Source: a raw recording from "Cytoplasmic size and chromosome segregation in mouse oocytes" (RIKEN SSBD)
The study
The authors artificially halve or double the cytoplasm of mouse oocytes, film controls alongside, and test whether cytoplasmic size affects the acentrosomal spindle, the chromosomes and the control of anaphase entry in meiosis I.

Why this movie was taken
It is one recording of many, collected to compare oocytes of different cytoplasmic size. Whether this oocyte is halved, doubled or control was not recorded, nor was the stage at the first frame. Left panel: confocal fluorescence, a maximum projection of 11 planes 4 µm apart. The archive names no markers; green (EGFP channel) is probably spindle microtubules and magenta (mCherry channel) probably chromosomes, both inferred. Right panel: transmitted light, middle plane only. 0.119 µm per pixel, field 53 µm, so part of the cell may lie outside the view. 200 frames, about 5.04 min apart, 0 to 1003 min; 30 frames are missing and black. Jumps of the whole field are probably the microscope re-centring. Images are smoothed, gamma 0.8, with one fixed contrast per channel, so a weak channel can show mostly background; bleaching is uncorrected. The recording was not chosen for what it shows and may be uneventful.

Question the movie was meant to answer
How do the spindle and chromosomes behave over time in meiosis I in an oocyte of this cytoplasmic size, and do the chromosomes segregate?

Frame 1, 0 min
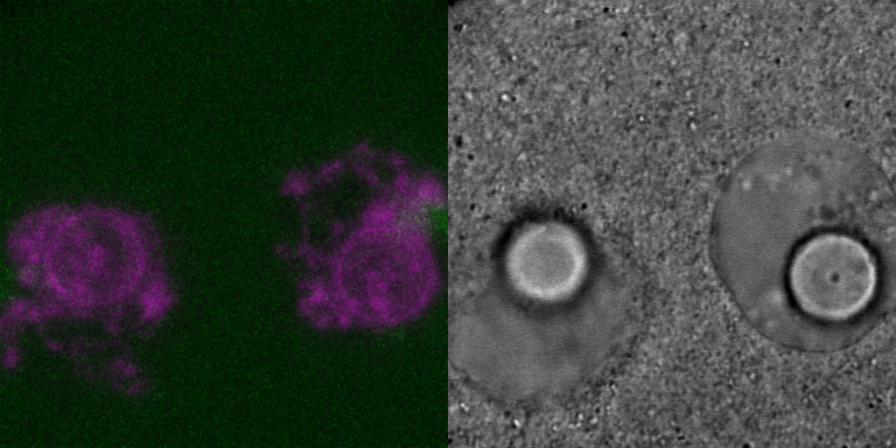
This mouse oocyte is still in prophase I, before nuclear envelope breakdown. Two germinal vesicles sit in granular cytoplasm with no visible membrane between them. A normal oocyte has one, so this suggests two nucleated oocytes were fused, giving extra chromosomes as well as cytoplasm, though the field is too small to prove it.

Each nucleus is smooth and about 20–25 µm across, with one compact nucleolus. The probable chromosome marker rims each nucleolus and extends as clumps and strands through the nucleoplasm. This resembles the surrounded-nucleolus state, which in other work marks fully grown, transcriptionally quiet oocytes competent to mature. The right envelope is sharp; the left is blurrier, probably because it lies off the focal plane.

No spindle exists yet. The probable microtubule signal is near background, apart from a faint patch overlying the right nucleus and a trace at the left one, possibly perinuclear microtubule-organizing centres.

Normally, Cdk1 activation dissolves the envelope, and microtubules organized by these acentriolar centres and by chromatin build a bipolar spindle. Bivalents align, the checkpoint releases APC/C, and homologues separate into oocyte and polar body. The experiment asks whether cytoplasmic volume alters spindle assembly, alignment and anaphase timing. Here, two chromosome sets might also build one spindle or two.

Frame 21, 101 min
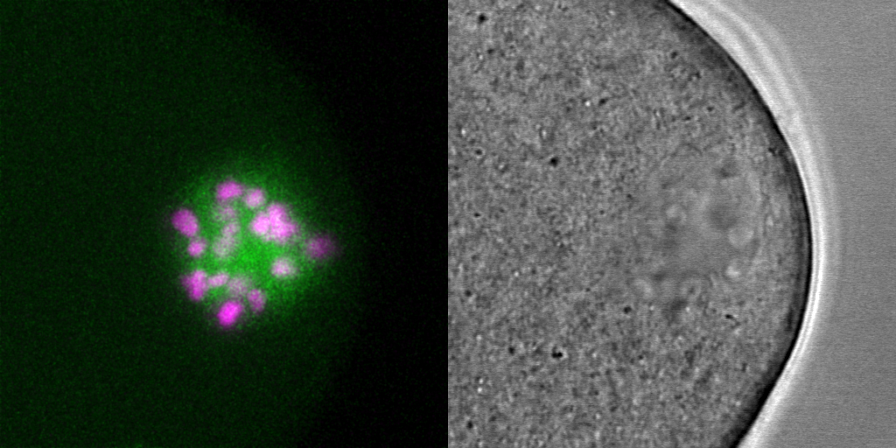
The oocyte has resumed meiosis and, around the one nucleus still in view, is building a ball of microtubules without centrosomes or clear poles. At 35 min the envelope was crumpled but present, with an intact nucleolus, thicker chromatin strands and faint microtubule signal beside the indented side. By 40 min envelope and nucleolus were gone, so breakdown took about 5 min or less, as expected from Cdk1-driven lamina and nucleolar disassembly.

The chromosomes first drew into a tight clump, then resolved into compact bodies while microtubule signal rose strongly from about 60 min, probably through nucleation by chromatin and organizing centres. At 101 min many bodies ring a microtubule-rich core, as in early prometaphase in other mouse oocytes, where chromosomes move to the ball's surface before bipolarity. There is no plate yet.

I count roughly 15–20 bodies, with overlaps, closer to one set (20 bivalents) than two. The second nucleus drifted out of the field by 35 min as the view re-centred on the first, and its fate is unknown. The cortex now in view fits a circle about 88 µm across, against 70–80 µm for a normal mouse oocyte (PMC4728387). This supports a fused cell with enlarged cytoplasm, although one short arc cannot prove it.

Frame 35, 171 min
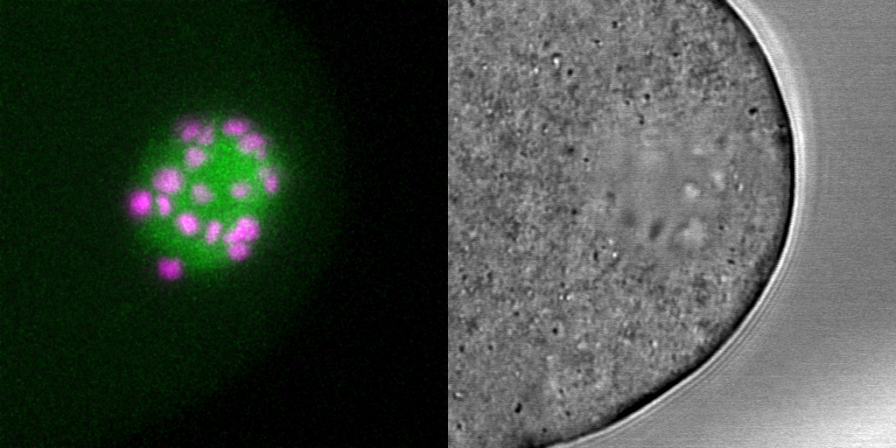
The oocyte is enlarging and filling in its microtubule ball without yet forming a stable bipolar spindle. Microtubule signal has become denser and more even, which probably reflects continued nucleation and sorting by motors such as kinesin-5, and granules are largely excluded from this region.

The chromosomes are still mobile and not aligned. At 136 min many ringed a microtubule core, which could be a prometaphase belt seen near end-on or simply chromosomes on the ball's surface. The mass looked elongated at 146 min (about 23 by 15 µm) but rounder again by 171 min (about 18–19 µm). This could be unstable early bipolarity, or a spindle tilting in the projection.

One chromosome sits at the edge of the ball, apart from the rest, from 136 min onward, probably not yet carried inward. About 17 bodies are countable, again fitting one set of 20 bivalents.

At roughly 130 min after envelope breakdown, the lack of a plate is no delay: in other mouse oocytes, bipolarity and alignment take several hours.

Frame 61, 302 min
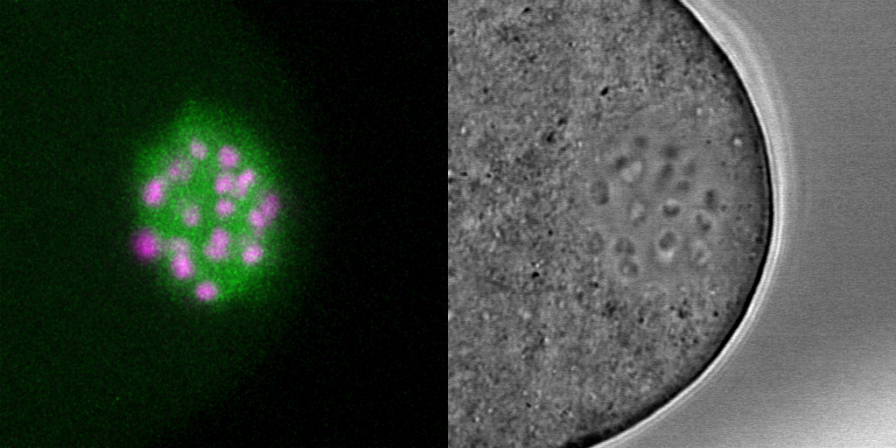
The oocyte is still in prometaphase as far as this view shows, and its microtubule ball is turning into a longer structure. Until about 242 min most chromosomes ringed a dense microtubule core, in a ring about 20 µm across, as a prometaphase belt would look if seen near end-on. From 252 min microtubules spread past the chromosomes on opposite sides, and by 302 min the mass measures about 23 by 17 µm with a blunt tip at one end. Motors that slide antiparallel microtubules, such as kinesin-5, probably drive this. A tilting spindle could also contribute, because the projection hides depth; a bipolar spindle pointing partly toward the viewer would look like this too.

The chromosomes now overlie the core as well as its margin. They have either moved inward or been enclosed as microtubules grew around them. At least one remains at the edge, and neither a polar body nor separating groups are visible.

At about 4.4 h after envelope breakdown, many control mouse oocytes in other work are bipolar. Slowness is not shown here, because poles and plate cannot be judged along the viewing direction. About 17–20 bodies still fit one chromosome set.

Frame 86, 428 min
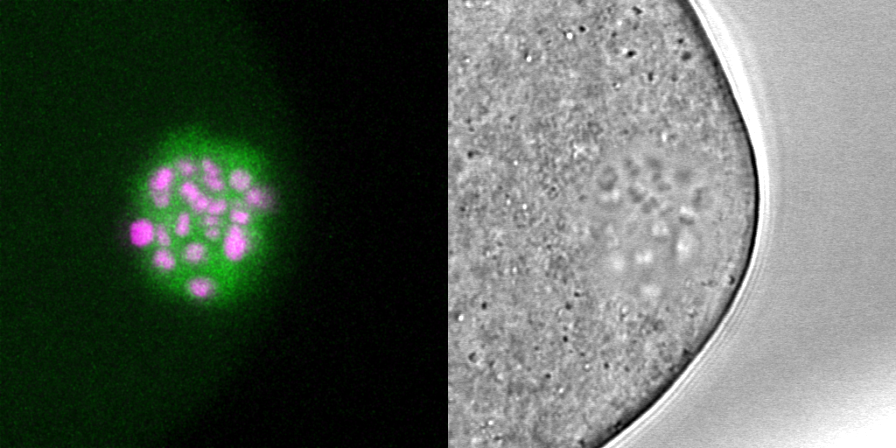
The oocyte is probably gathering its bivalents into a plate on a spindle that points steeply through the image. The elongated outline of 302 min was lost by 343 min (about 20 by 18 µm), and the mass is now about 21 by 17 µm. A bipolar spindle tilting toward the viewer best explains this, though weak poles re-rounding cannot be excluded.

Several central bivalents were stretched obliquely in much the same direction at 323 min, so kinetochore microtubules were probably already pulling along a common axis. By 398 min the chromosomes form an oblique band about 18 by 13 µm, with microtubules beyond it on both sides. At 428 min they change focus steadily from one end of the group to the other in the single transmitted-light plane, as a sloping, flattened plate would.

A bright body protrudes at one side and another lies near the far end, so alignment may be incomplete. At about 6.5 h after envelope breakdown this is not clearly late. Chromosomes separate well enough to count about 20, strengthening the case for one set.

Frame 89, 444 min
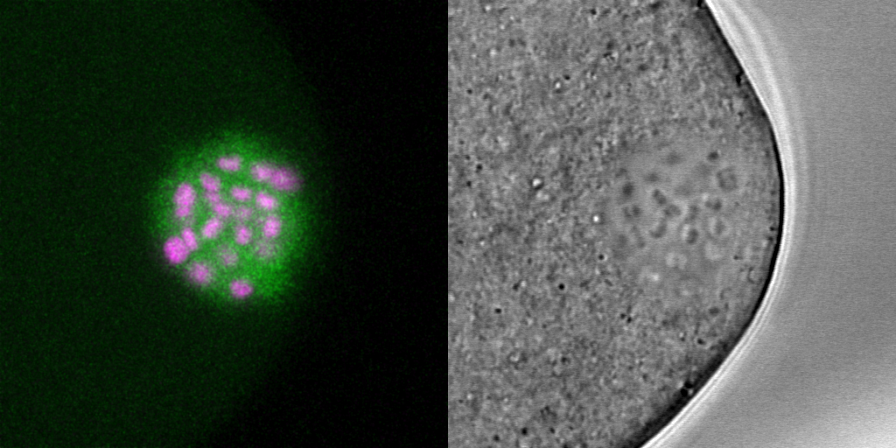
The oocyte remains before anaphase: no groups of homologues separate and about 20 bodies are still countable. Its chromosomes and microtubules appear to turn together. The protruding body at one side, the pair opposite and the body at the far rim all swing the same way, by roughly 10–15° in 15 min, so the bivalents are probably held in one mechanically linked spindle. The protruding body now lies closer to its neighbour but remains at the margin.

The chromosomes most likely form a broad, somewhat tilted plate viewed nearly along the spindle axis. The microtubule mass is still nearly round (about 20 by 18 µm), yet most bodies show together in the single transmitted-light plane and differ in focus progressively toward one end. A ball of scattered chromosomes would not sort by depth in this way, so delayed alignment is not supported.

The spindle centre lies about 12 µm beneath the cortex, slightly closer than the 14 µm of 200–320 min, so any migration is short and slow.

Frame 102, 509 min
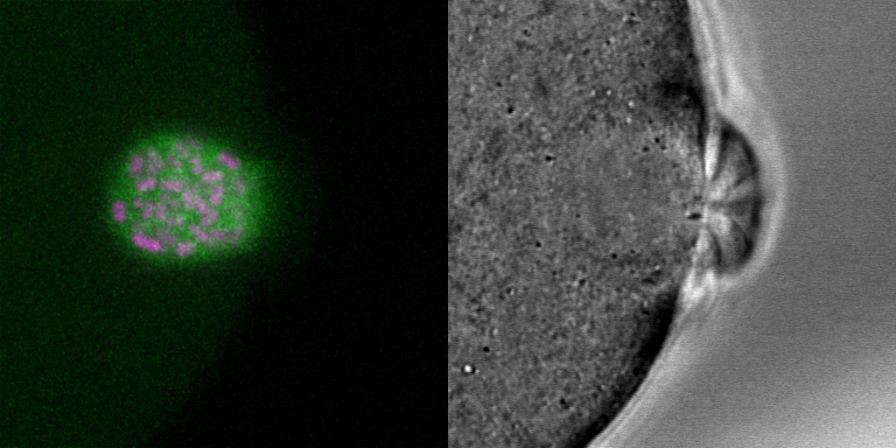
The oocyte enters anaphase I between 499 and 504 min. Through 499 min about 20 bivalents persist, most of them in focus together in the single transmitted-light plane, as in a metaphase plate seen along the spindle axis; the bright outlier joins the others or shifts in depth by 489 min. By 504 min the bodies become smaller, dimmer and more numerous, with roughly 30–35 or more countable. That fits each bivalent splitting into homologues, as when APC/C activates separase, which cuts cohesin along chromosome arms. Onset is about 7.7 h after envelope breakdown, within the usual range for mouse oocytes.

The cortex is still smooth at 504 min and by 509 min bulges into a granule-poor dome, about 18 µm wide and 7 µm high, with radial folds. It is probably the start of polar body extrusion, driven by actomyosin near the spindle, though it holds no chromosomes yet.

The spindle now lengthens toward this dome (about 19 by 15 µm), but the homologues still cover it without two groups. They probably overlap in depth, as an end-on plate predicts, though uneven separation is possible. Segregation is therefore not yet shown.

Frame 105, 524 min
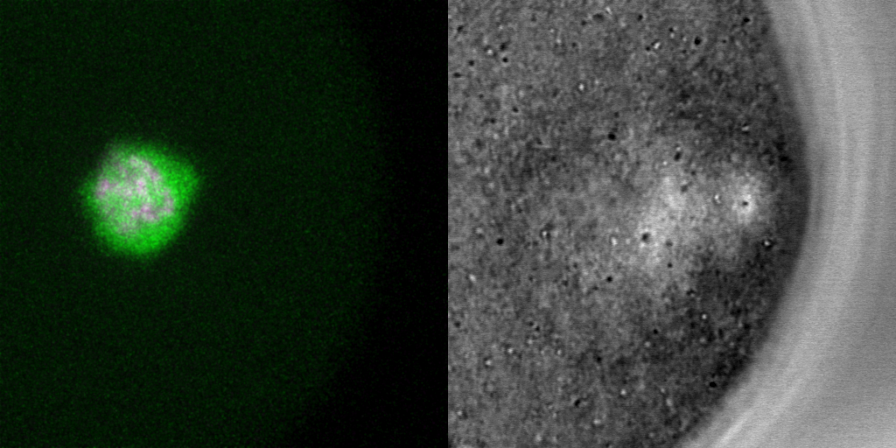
The oocyte is probably progressing through anaphase I, but its two homologue groups cannot be told apart. The chromosomes draw from a field about 15 µm across into a dim, clumped mass about 10 µm wide. Microtubules become denser and extend beyond it, mainly on one side, and the whole spindle rounds to about 15 µm. This suggests homologues gathering along an axis pointing steeply through the stack, with two groups stacked in depth. The elongation toward the dome was therefore not sustained in this view.

By 514 min the folded dome becomes a smooth, granule-poor lobe of about 12 by 8 µm, fitting actomyosin narrowing its base. It then blurs, shrinks and is gone from this plane at 524 min. It could have retracted, but the chromosomes fade from transmitted light too and the cell outline widens, so the oocyte probably rolled or the focus shifted. The apparent 19 µm spindle–cortex gap is thus not evidence of retreat. Neither segregation nor a completed polar body is shown.

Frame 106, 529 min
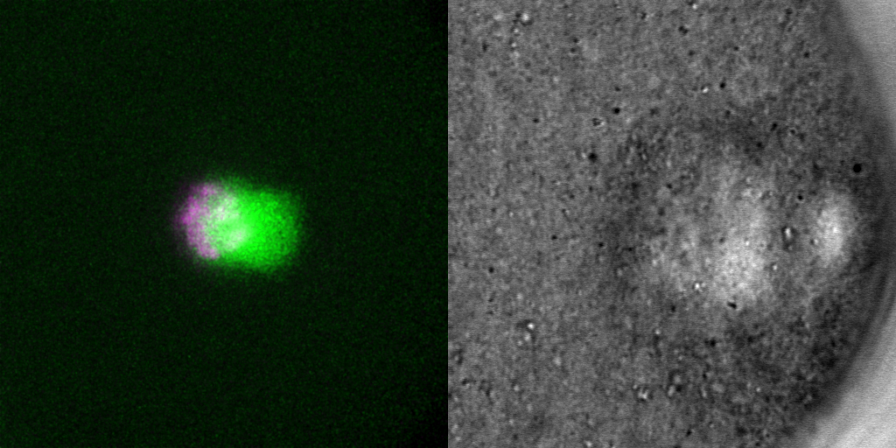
The oocyte's spindle is now clearly polarised, as expected in mid to late anaphase I: one chromosome group caps its inward end while dense microtubules extend toward the cortex. The dim clump of 524 min now appears as a curved band about 9 µm long, probably homologues drawn together near one pole. The spindle measures about 14 by 11 µm in projection, and its chromosome-poor side fits a central spindle forming between separating sets.

This supports my idea of a steep axis, now tilted more sideways by rotation of the spindle or the oocyte. Spindle, cortex and clear zones mostly shifted together, so little of the displacement is migration.

The partner group is not resolved. Two paler chromosome-positive patches lie about 4–5 µm inside the band; they could be that group, or the far side of the same tilted cap. It could also be hidden by strong microtubule signal or lie outside the stack. A granule-poor patch beneath the cortex may be the out-of-focus polar body base, but holds no visible chromosomes. Segregation is more likely, but unproven.

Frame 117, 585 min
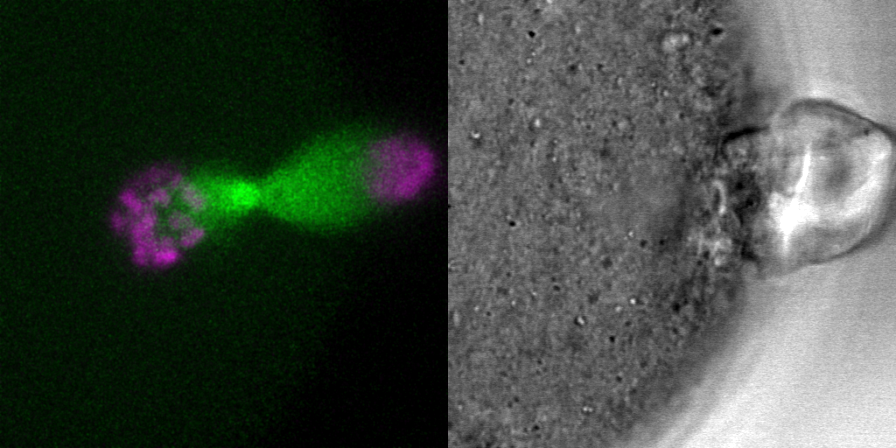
The oocyte has segregated its homologues into two groups and is finishing a very asymmetric division, with one group in the oocyte and the other now inside the first polar body. The partner group emerged faintly at the cortical end of the spindle by 539 min, so the paler patches I considered at 529 min were probably part of the inner set. The groups stayed about 18–20 µm apart until 565 min, then reached about 30 µm by 585 min; central-spindle sliding probably drives this, though rotation into the plane could exaggerate it.

Microtubules pinched into an hourglass from 549 min, leaving a bright neck 2–3 µm wide at the base of the polar body. This fits an actomyosin ring compressing antiparallel microtubules into a midbody, but abscission is not shown.

The oocyte's set loosened from a band into a ring of separate bodies about 11 µm across, possibly preparing for meiosis II. No chromosome visibly lags in the neck, but the blurred polar set prevents counting, so equal segregation remains untested.

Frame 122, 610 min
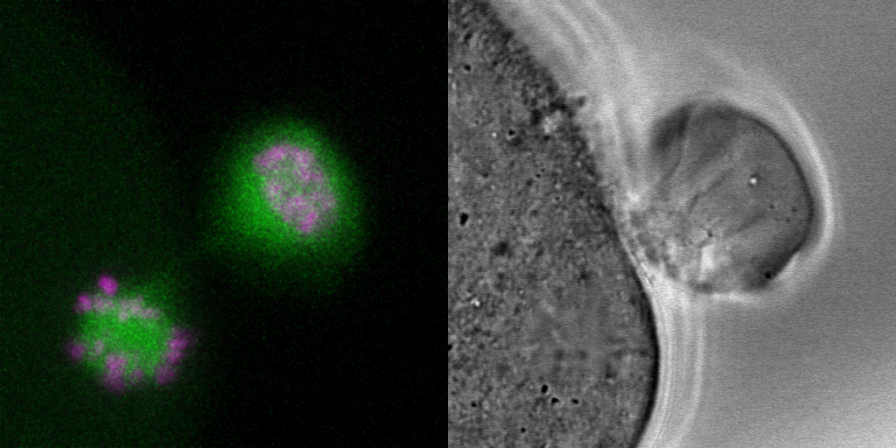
The oocyte has left anaphase and is building a new microtubule array around its retained chromosomes, the start of meiosis II. The spindle midzone goes first: its neck is a thin, bright thread at 590 min, broken or very dim by 595 min and undetected by 600 min. The oocyte-side wedge then fades as a dense core about 10 µm wide grows among the chromosomes, now separate bodies around its margin. This resembles prometaphase I on a smaller scale. No nucleus re-forms, and chromosomes stay compact, fitting the known renewed rise of Cdk1 activity, with chromatin and organizing centres probably driving nucleation.

The polar body rounds up beside the oocyte, with diffuse microtubule-channel signal and no clear spindle. Its chromosomes change from a bar about 9 µm long at 600 min to a paler, mottled oval, probably a flat plate turning face-on, although loosening is possible.

Losing the bridge signal suggests disassembly, but neck rotation out of the stack could contribute; abscission remains unproven. Overlap still prevents checking segregation accuracy.

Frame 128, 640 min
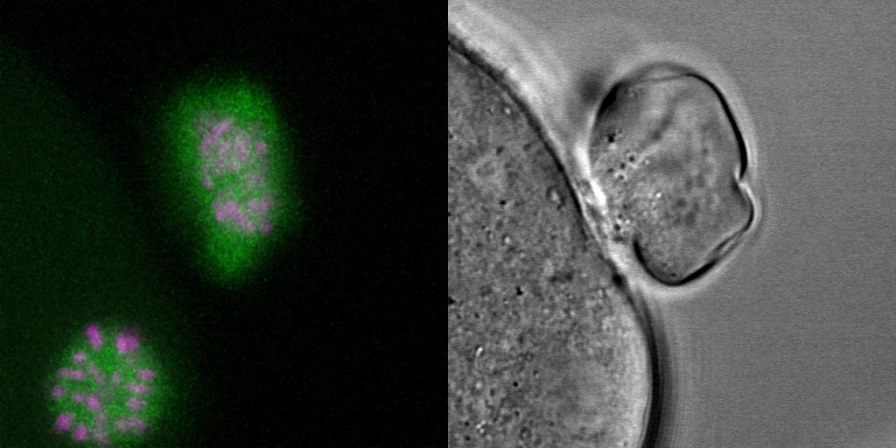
The oocyte is spreading its retained chromosomes through a growing meiosis II microtubule array. The core they ringed at 610 min is occupied by chromosomes from about 620 min, and the bright outlier joins the others by 630 min. The array draws out to about 18 by 12 µm at 625–630 min, then looks round again (about 13 µm) by 640 min, so a bipolar spindle may have formed and turned toward the viewer. About 20 compact, short bodies are resolved, matching the 20 dyads expected after equal segregation; overlap and the nearby field edge keep this provisional. The even spread is either late prometaphase or a metaphase II plate seen along its axis. Firm poles are not visible, so I cannot choose.

The polar body's chromosomes lengthen to about 15 by 8 µm and show paler gaps between small bodies, mainly from 625 min. This favours loosening over the face-on plate turn I preferred. Its microtubule-channel signal stays diffuse, without a spindle.

The polar body itself stretches to about 26 µm and its creased surface ends in one notch, probably from a still-contractile cortex. The notch lies level with a chromosome gap, but a second division is not shown.

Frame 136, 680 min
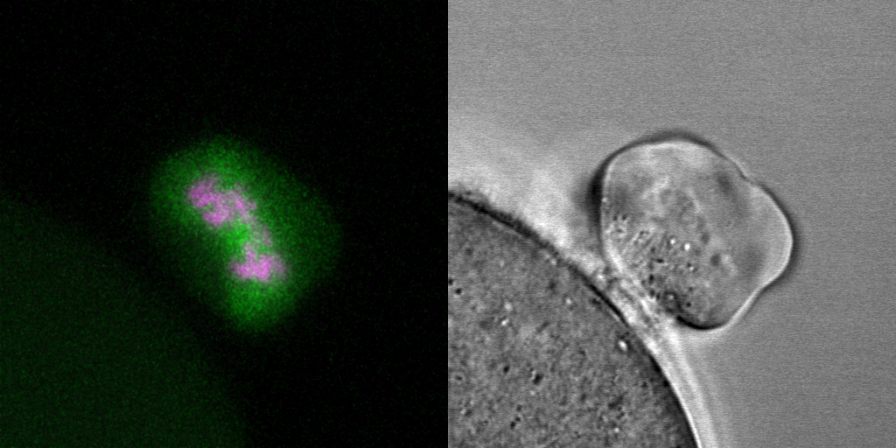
The polar body is gathering its chromosomes into two groups while the oocyte holds its own set, probably in metaphase II arrest. Through 665 min about 20 oocyte dyads stay evenly spread across 12–13 µm. Many now also appear as pale spots in the single transmitted-light plane, favouring a flat plate seen along the spindle axis over the late-prometaphase alternative. They are outside the field at 680 min.

In the polar body, one end's chromosomes compact into a bar about 6 µm wide by 655–660 min, and the rest then draw into a larger, irregular clump. Their centres lie about 9 µm apart at 680 min, joined by a thin chain of chromosomes beside brighter microtubule signal. Disorganised microtubules probably pull on them. This could be an incomplete, anaphase-like separation, but clumping in a deteriorating polar body is equally possible.

The sharp notch has smoothed into shallow dents, so it was not a lasting cleavage furrow.

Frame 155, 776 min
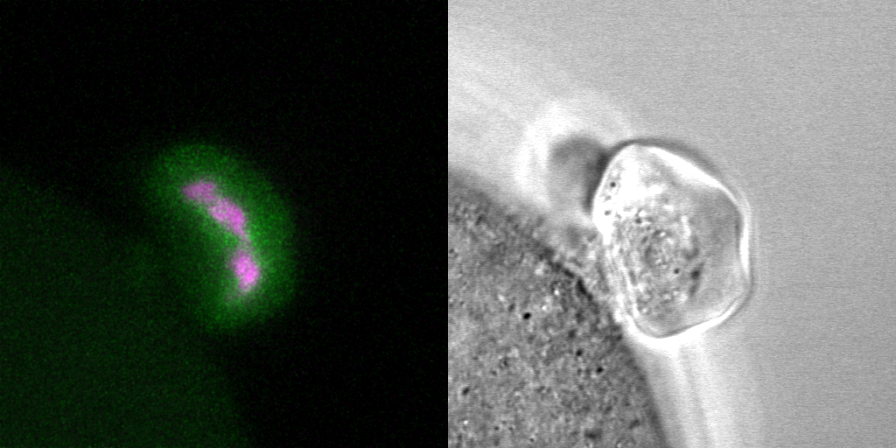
The polar body is compacting its chromosomes without moving its two groups farther apart, so a continuing anaphase-like separation is less likely than collapse onto themselves. The group centres stay about 8–9 µm apart. Their ragged outlines draw in from about 726 min, and by 776 min one group is a bar about 9 µm long and the other a clump about 3 by 5 µm, joined by a narrow strand.

The brighter microtubule patch between the groups disappears and the polar body's signal falls by about a fifth by 736 min, then levels off. The oocyte's own cytoplasmic signal stays almost constant, so this is not mainly bleaching; remaining microtubules probably disassemble or protein is lost. With the polar body narrowing after a brief stretch at 711 min, this fits early deterioration, common in mouse polar bodies; death is not shown.

A rounded body about 7–8 µm wide, in focus beside it from 711 min, carries weak but definite microtubule-channel signal, roughly a quarter of the oocyte's. It is therefore probably a cytoplasmic fragment or bleb, perhaps shed by the polar body, rather than debris.

The oocyte's chromosomes remain outside the field, so its arrest cannot be tested here.

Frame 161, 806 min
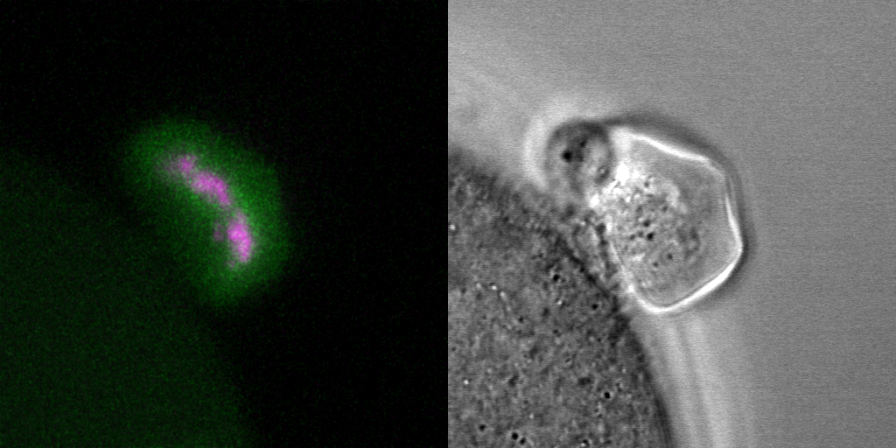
The polar body has largely stalled: its chromosomes neither separate further nor merge, and no spindle returns. The two group centres stay about 8 µm apart, still linked by a narrow strand, while their axis turns by roughly 10°. This supports collapsed chromosomes without effective spindle forces over a slow anaphase. Their outlines turn slightly patchy by 806 min, which could be loosening, early breakdown or simply tilt, so compaction has not clearly continued.

The polar body's outline becomes more faceted, with granules beside the oocyte and a clear outer zone. Diffuse microtubule-channel signal extends through that zone, so it is probably organelle-poor cytoplasm rather than empty space. No bursting or lysis is seen.

The rounded neighbour now shows dark granules and overlaps the polar body, partly because it comes into focus. Its granular contents fit a polar body fragment or bleb.

The visible oocyte cytoplasm stays evenly granular, without fragmentation. A microtubule-rich patch appears at the field edge, below the polar body, at 791–796 min, probably the margin of the persisting meiosis II spindle, but its chromosomes remain out of view.

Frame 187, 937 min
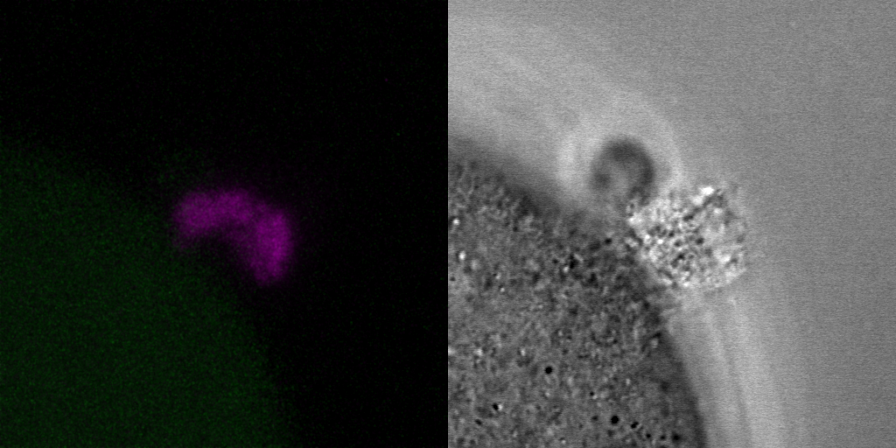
The first polar body dies by lysis between 897 and 902 min, while the oocyte stays intact. Until then its outline and diffuse microtubule-channel signal persist, apart from a faint chromosome-positive strand that comes loose beside one group by about 857 min. At 897 min the facets round into a smooth oval, perhaps from swelling. Five minutes later about 98% of that signal is gone and a granular remnant about 14 µm wide is left. The oocyte keeps its signal, so this is not detector failure. The membrane probably ruptured and soluble EGFP protein escaped.

Most of the probable chromosome marker remains, as expected if bound to chromatin. The two groups, still separate at 902 min, swell and blur by 937 min into a dim, curved band of nearly twice their former area, in which two lobes can still be told apart. This is probably passive swelling after ionic balance was lost, not segregation.

The oocyte neither leaks nor collapses, which strongly suggests abscission, or at least a sealed bridge, had separated the two cytoplasms beforehand. The rounded neighbour also survives and keeps its own weak microtubule-channel signal, so it is a separate, membrane-bound cytoplasmic body, probably a polar body fragment. The oocyte's chromosomes remain out of view, though the edge of its microtubule array shows at 816–852 min.

